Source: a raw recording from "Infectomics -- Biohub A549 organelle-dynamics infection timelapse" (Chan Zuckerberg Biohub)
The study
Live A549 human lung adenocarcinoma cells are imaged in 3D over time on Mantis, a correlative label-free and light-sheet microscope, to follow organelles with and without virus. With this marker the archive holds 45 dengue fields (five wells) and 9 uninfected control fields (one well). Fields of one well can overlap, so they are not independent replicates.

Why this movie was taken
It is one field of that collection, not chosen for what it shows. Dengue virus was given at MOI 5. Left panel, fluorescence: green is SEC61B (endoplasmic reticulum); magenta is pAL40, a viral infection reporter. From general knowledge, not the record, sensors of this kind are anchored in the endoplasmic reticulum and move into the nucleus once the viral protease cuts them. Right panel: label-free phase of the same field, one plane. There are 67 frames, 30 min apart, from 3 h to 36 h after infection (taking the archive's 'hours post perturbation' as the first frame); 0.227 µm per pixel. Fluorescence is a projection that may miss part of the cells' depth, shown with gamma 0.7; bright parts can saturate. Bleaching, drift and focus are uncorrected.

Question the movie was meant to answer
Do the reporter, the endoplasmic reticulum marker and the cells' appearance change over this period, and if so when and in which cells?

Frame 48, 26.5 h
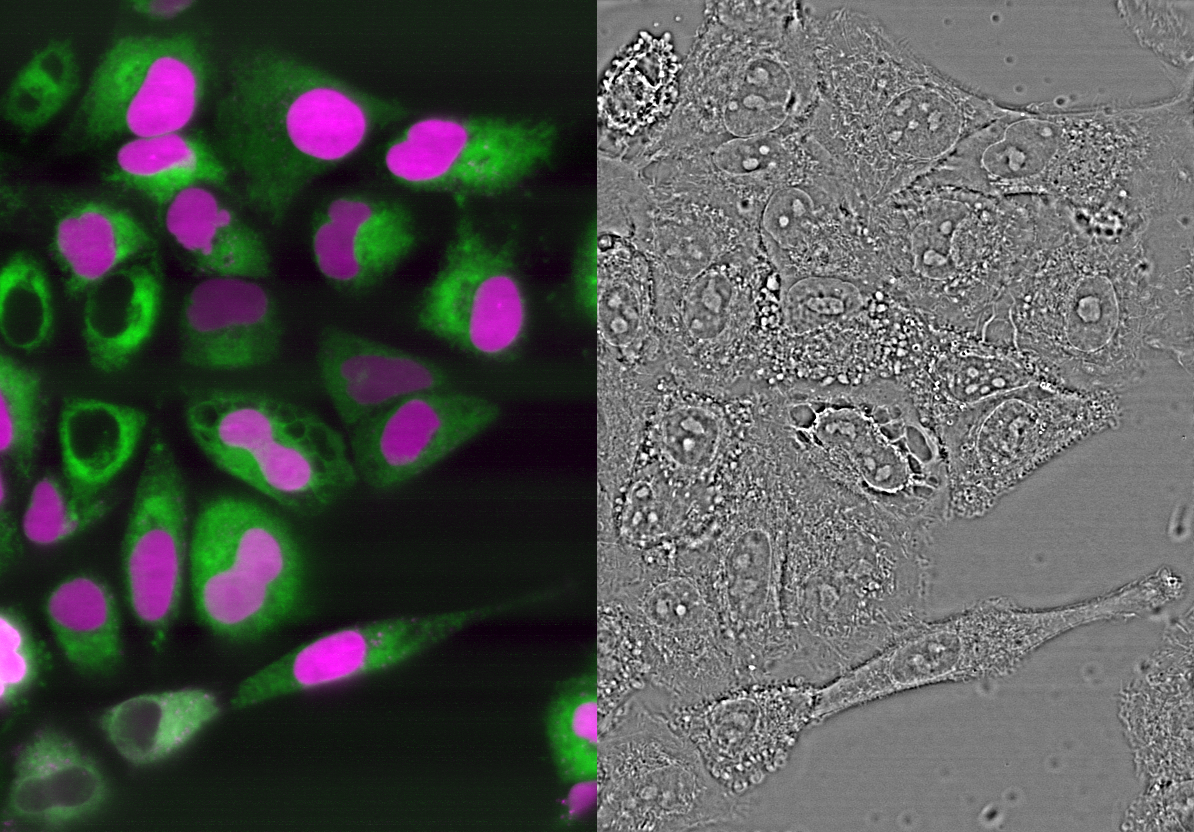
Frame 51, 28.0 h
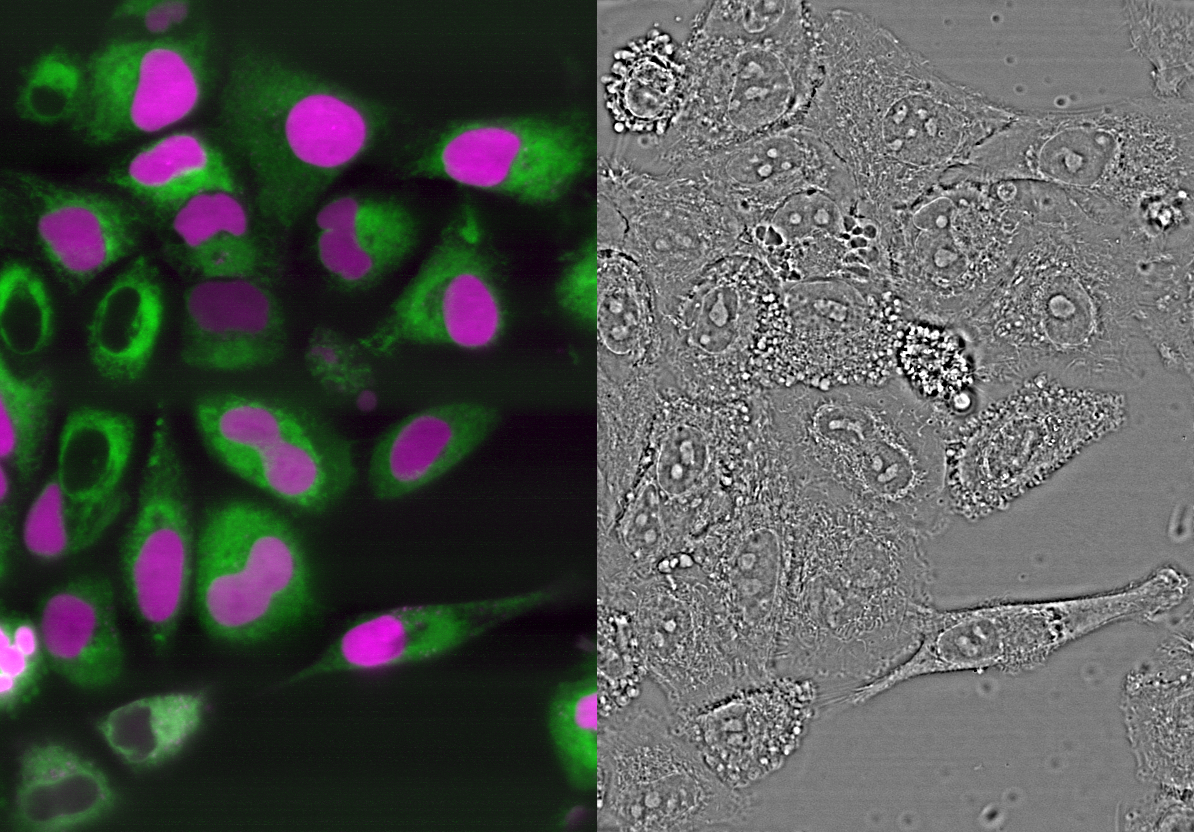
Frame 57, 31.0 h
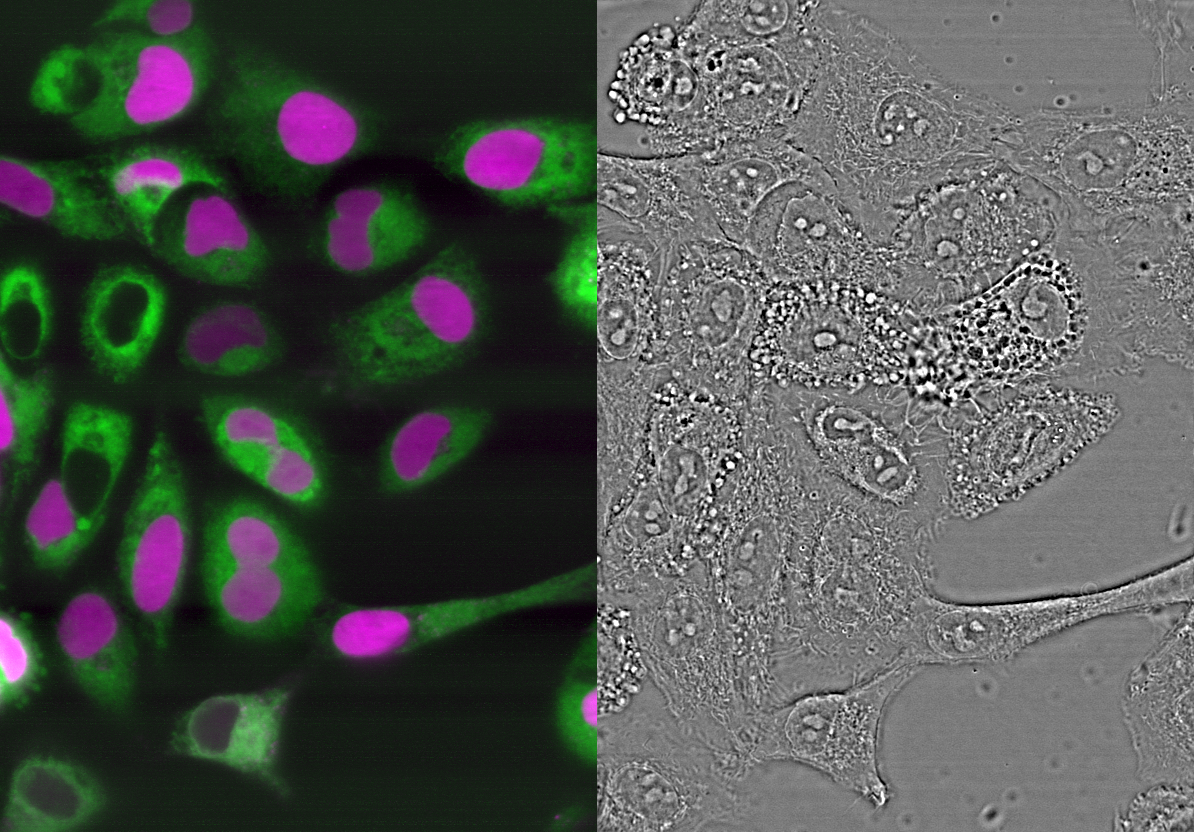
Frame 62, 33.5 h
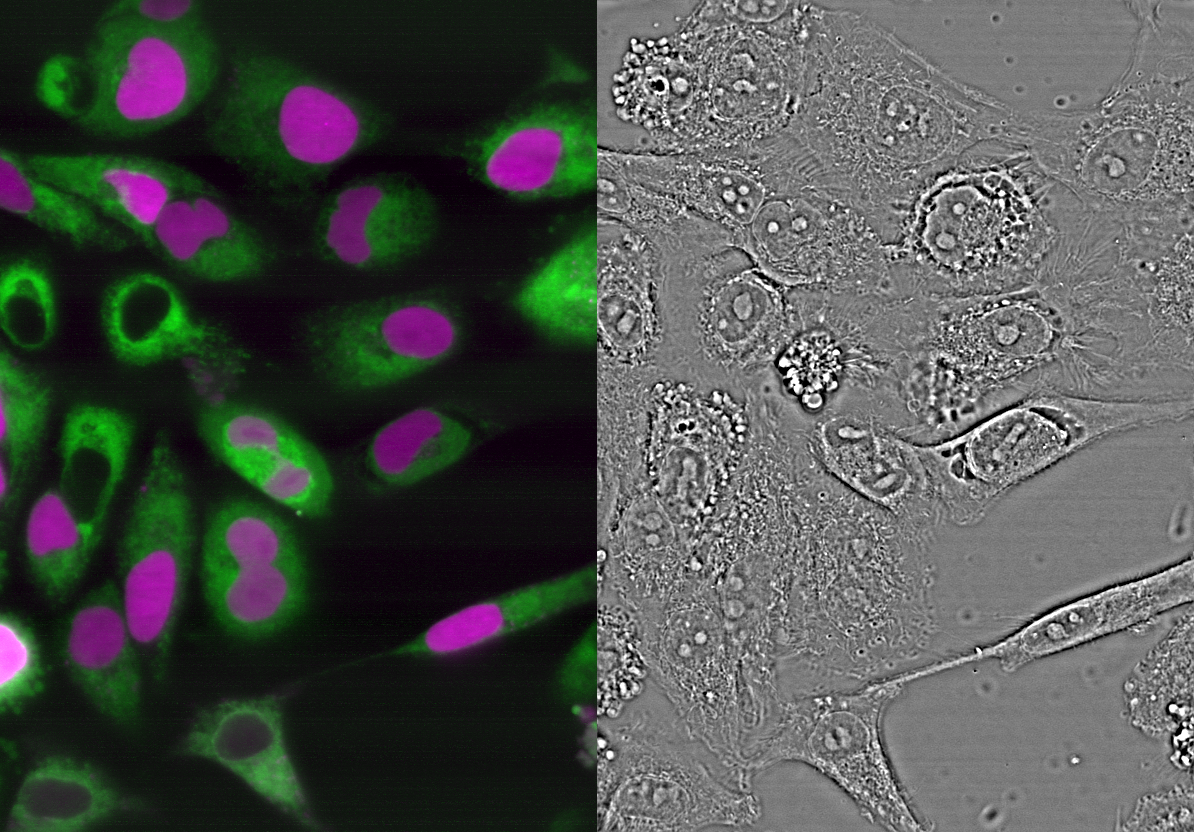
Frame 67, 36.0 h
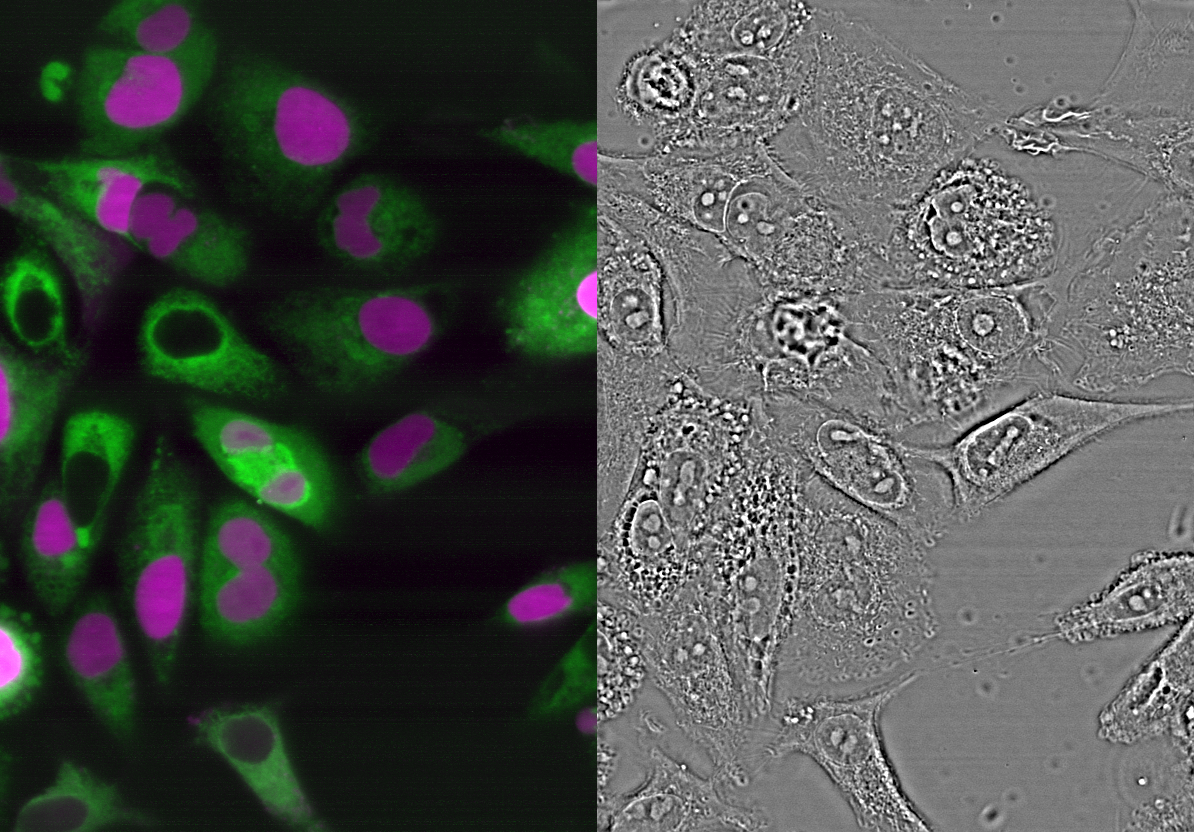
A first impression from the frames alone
Large SEC61B-excluding spaces open and close in separate cells within hours. Seen in frames: at 26.5 h round spaces reduce the strong-SEC61B daughter's peripheral ER to thin strands, yet it is nearly normal by 28 h. Similar episodes appear elsewhere at 28.5-29, 30-32 and 32-33.5 h, with nuclear pAL40 retained. Background notes report none in the control fields. Inference: reversible swelling of ER lumen, endosomes or macropinosomes, perhaps from disturbed ion or water handling. Reversibility argues against a one-way vacuolating death.

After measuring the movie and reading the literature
Dengue-infected cells fill with bubbles, then recover
About a day after dengue virus was added, single infected lung cells fill with clear bubbles that push the endoplasmic reticulum into thin walls, and 7 of 10 cells followed lost them again within about 1.5 to 4 hours; whether the virus causes this is not tested.

Infection as cause, the bounding membrane and fluid movement could not be tested here. What is seen is this: about a day after dengue virus was added, single cells fill with clear spaces, and 7 of 10 followed cells lost them again; one mostly did and two did not.

The clearest is the upper strong-SEC61B cell. Its ER is continuous at 25.5 h, reduced to strands between large polygonal spaces at 26.5-27 h, and free of them at 28 h, drawn in towards the nucleus. Phase, a single plane from a separate optical channel, shows the same closed spaces. Projection, gamma or bleaching therefore cannot have produced them, although filtering may exaggerate their edges and 30-minute sampling may hide repeated openings. The migrating cell, the upper-cluster cell with the dimmer nucleus (not the one first named) and the upper free-edge cell follow between 27.5 and 32.5 h, and the lower free-edge cell from 32 h. Openings are asynchronous, which argues against a bath change.

In well A4 a cell passes through a full honeycomb at 26-27.5 h and is clear at 28 h, while another stays vacuolated for 9 h. In well B2 two of three followed cells close. The reporter was nuclear in 9 of 9 cells viewed, but most cells are positive, so this shows no enrichment. Closed cells stayed spread for the 2.5-4.5 h viewed; later death is not excluded.

None of 24 control frames shows a honeycomb; the same grid would catch all five main-movie episodes. But the three control fields share one denser well, and two contain cells with isolated vacuoles, so 'none in controls' holds only for the honeycomb form. An automated search missed several known episodes and adds little.

Nuclear area dips in three of four tracked cells, yet comparable changes occur without vacuoles, and the cells contract, so nuclear water loss is not claimed. SEC61B is often brighter at vacuole edges, but the same measure is positive without vacuoles. Enlarged endosomes or macropinosomes are slightly favoured over dilated ER, by analogy only. A corpse touching one cell may have triggered it.

There is no source paper. The nearest opened reports are reversible endolysosomal vacuoles with BK polyomavirus and, through a review, fatal ER-derived vacuoles with Zika. What is left as new is opening and closing within single cells of a dengue culture: a new case of a known kind. More control wells, inactivated virus, and membrane markers with a fluid tracer would decide it.

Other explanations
1. Gaps between cells, blebs or retraction: the spaces are closed polygons inside the cell outline with cytoplasm outside them. About 0.05 for the main episodes; late clefts in the upper free-edge cell may be this.
2. One-way vacuolating death: against, 7 of 10 cells closed and stayed spread for the 2.5-4.5 h viewed. For, 2 of 10 never closed, and later death is not excluded. About 0.15 that closing cells are merely delayed in dying.
3. Bath-wide osmotic, medium or focus change: openings range from 26 h to 32 h and adjacent cells are unaffected. About 0.03.
4. Light damage, density or culture ageing without viral cause: controls had the same imaging and no honeycombs, but come from one denser well and do have isolated vacuoles. About 0.25.
5. Dying neighbours (debris or released virus): cell A was vacuolated before its neighbour broke down at 27-28 h, but the upper free-edge cell touches that corpse when its vacuoles open. About 0.2 as trigger in some cells.
6. Cell contraction: nuclear dips may be shape change alone, since the cells also round up and projected area falls at other times. Not excluded, so no claim of nuclear water loss.

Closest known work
PMC11581322 (passages opened), nearest for reversibility: BK polyomavirus gives transient vacuoles in kidney epithelial cells, obvious at 6 and 24 h and hardly visible at 48 h; they carry endo-/lysosomal markers, with ER lying between them, and late ones occur mainly next to lysed cells. Same: virus-linked, reversible, ER displaced. Differs: DNA virus, early wave driven by massive uptake, long-lasting; here dengue, about 26-34 h, 1.5-4 h per cell.
PMC6971992 (review, passages opened), nearest for the virus family: reports Monel et al. 2017 (not opened), Zika ER-derived vacuoles seen by time-lapse and electron microscopy, ending in paraptosis-like death. Same: flavivirus, large vacuoles. Differs: fatal outcome, no reversal in the passages read.
PMC9640912 (passages opened): dengue ER reporter time-lapse in U2OS cells, nuclear reporter from about 8 h, ER signal rises; imaging stops at about 24 h or earlier, no vacuoles in the passages read.
PMC9555206 (abstract only): heparin inhibits Zika-induced vacuoles. PMC8121593 (abstract only): dengue vacuolates monocytes in whole blood. PMC10754076 (abstract only): flavivirus gathers ER near the nucleus.
Left as new: per-cell opening and closing of vacuoles in a dengue culture.

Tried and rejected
Dark-object counts in phase: f47-67, dengue 34-87 (main), 29-84 (A4), 40-113 (B2); controls 8-57, 4-34, 0-7. Ranges overlap, and the count also includes corpses, blebs, edge halos and image corners, so it is not used as evidence of vacuoles.
Its 18 strongest hits per movie show no control honeycomb, but many are image corners, and the same list misses cell A, the migrating cell, the upper-cluster cell and two B2 cells. A negative from it is therefore weak; the control claim rests on viewed frames.
SEC61B hole area: A rises 248 -> 372 um2 (f46-48), but includes gaps outside the cell and is already 245 um2 at f40; B peaks at 312 (f48) against 300 at f43 before any honeycomb. Not specific.
SEC61B edge profiles: also positive without spaces; rejected as proof of an ER boundary.
pAL40-negative cells in the main movie: no honeycomb in 8 frames viewed, one with 3-4 small persistent vacuoles; too few to serve as a control.
Migrating nucleus at f62 (522 um2): segmentation failure, discarded.
My first draft swapped the well names, claimed two reversible A4 cells and survival for 4-8 h; all are corrected here.

